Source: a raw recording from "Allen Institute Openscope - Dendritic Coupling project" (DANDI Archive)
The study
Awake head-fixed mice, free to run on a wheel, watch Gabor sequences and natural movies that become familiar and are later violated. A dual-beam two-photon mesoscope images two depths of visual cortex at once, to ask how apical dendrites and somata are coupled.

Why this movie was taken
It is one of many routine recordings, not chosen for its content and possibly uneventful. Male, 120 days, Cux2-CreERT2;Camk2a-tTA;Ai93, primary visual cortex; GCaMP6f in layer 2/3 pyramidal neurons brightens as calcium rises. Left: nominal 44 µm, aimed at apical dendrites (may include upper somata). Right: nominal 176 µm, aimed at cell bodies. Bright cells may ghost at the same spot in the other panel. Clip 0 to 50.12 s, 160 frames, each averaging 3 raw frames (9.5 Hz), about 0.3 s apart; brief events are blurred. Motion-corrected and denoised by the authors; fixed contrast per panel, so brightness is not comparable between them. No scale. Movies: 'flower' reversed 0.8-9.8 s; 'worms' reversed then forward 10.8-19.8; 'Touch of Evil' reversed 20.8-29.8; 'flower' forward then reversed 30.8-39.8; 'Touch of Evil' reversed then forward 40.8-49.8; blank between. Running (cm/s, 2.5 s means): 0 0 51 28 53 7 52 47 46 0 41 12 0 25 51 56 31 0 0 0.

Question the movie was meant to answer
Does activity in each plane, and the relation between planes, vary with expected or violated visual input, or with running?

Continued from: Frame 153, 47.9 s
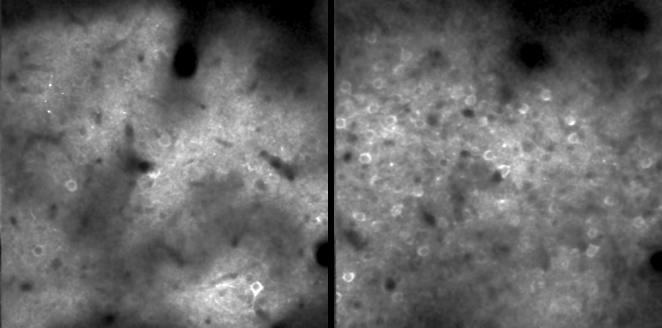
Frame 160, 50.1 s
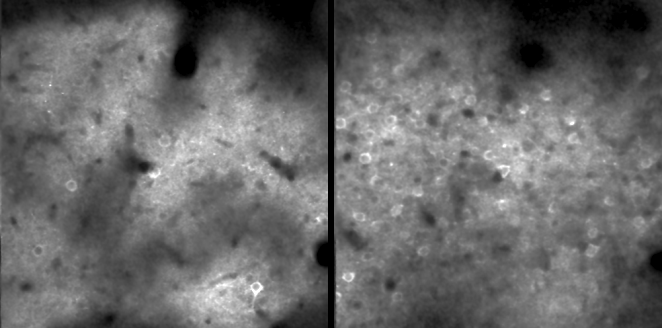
A different deep layer 2/3 neuron fires a brief, strong burst late in "Touch of Evil", while the sustained shallow signal weakens. Its soma, beside a small vessel, is a modest ring with a dark nucleus at 48.2 s, saturates at 48.5 s and is a ring again by 49.2 s, which fits a few closely spaced spikes followed by calcium clearance. A deep ring-shaped cell elsewhere flares weakly at 48.5 s only. Most other rings hold steady, and the shallow plane shows nothing at the main soma's lateral position.

In the shallow plane, a blotchy patch close to the earlier branched segment brightens at 48.2-48.5 s; it lacks that segment's two arms, so it is probably another process. The two main points of the beaded row dim unequally: the first keeps most of its signal at 50.1 s, while the second has lost about half of its rise yet still stands out. Spiking in the probable axon has therefore slowed rather than stopped.

Running averages 0 cm/s, so these events did not need locomotion. The screen blanks near 49.8 s and the neuron that fired in three earlier blanks has not clearly responded, though only about 0.3 s follows. The clip ends with sparse somatic firing and no traceable dendrite-soma pair, leaving coupling untested.

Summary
Layer 2/3 pyramidal neurons combine feedforward and local input near the soma with feedback onto apical tufts. Spikes and dendritic depolarization admit calcium, which GCaMP6f reports until pumps and buffers clear it. Here activity was sparse: single deep somata or small sets flared and mostly faded within one to two seconds. Many were the same structures returning. One deep soma fired in the blanks near 10, 20 and 40.5 s. One near the dim border fired only in "flower" (7.9, 32.5, weakly 36.3 s). A deep process (23.3, 42.6 s) and a ring-shaped soma (23.0, 25.2, 42.6 s) fired only in "Touch of Evil".

The shallow plane was mostly neuropil with a few somata, so it reached uppermost layer 2. A branch and a distant patch, probably dendritic, were active together in "flower" near 6 and 38.8 s; a different thin process was active in "Touch of Evil" (24.3 s, weakly 44.1 s). A ring-shaped shallow cell fired early in "worms" and again at its end (13.9, 19.9 s). A beaded row, probably axonal, was active from 44.1 s to the end.

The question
Partly for activity within each plane, hardly for the relation between planes. Activity varies with visual input: of 13 cases in which a site was active in two showings, 9 paired showings of the same movie, where about 3 would be expected by chance. This fits sparse episodes fixed in movie time, known from mouse V1 [PMC8397750]. In this mouse's session four days earlier, which showed "Touch of Evil" on the same schedule, sites at matching places were active at similar times. Running is not required, since the bursts at 42.9, 44.8 and 48.5 s came at zero average speed, and fast running alone (15.8-19.5 s) recruited few cells. Expectation cannot be isolated: "Touch of Evil" was never shown wholly forward, "worms" ran once, and running covaried with "flower". Neuropil rose and fell by only a few percent, together in both planes (correlation 0.90) and more often when deep cells fired. That could be shared network activity or shared illumination and focus, so it is not coupling. No dendrite was traced to a soma.

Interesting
1. The blank-active neuron began firing within about 0.3-0.9 s of three movie endings and was silent at the fourth (29.8 s), the only one of these four reached at low speed. It may signal movie offset, perhaps favoured by running. In the earlier session the best-matching site also fired in blanks, once weakly with the mouse still. I am confident of the recurrence, less of the role of running. Test with many blanks sorted by speed and preceding movie.

2. The "flower" soma peaked about 1.9 s from the clip's starting end when it ran backward and 1.7 s after the start when it ran forward. This could be a scene preference indifferent to play direction. Moderate confidence; test by aligning many forward and reversed trials to movie frames.

3. The deep process at 23.3 and 42.6 s had no visible parent soma, and the shallow branch began before the crescent soma's burst at 37.8 s. Local dendritic input is possible; an out-of-plane soma is equally plausible, so confidence is low. Test by reconstructing the cells and imaging connected dendrites and somata simultaneously, faster, with a calcium-insensitive label for motion.

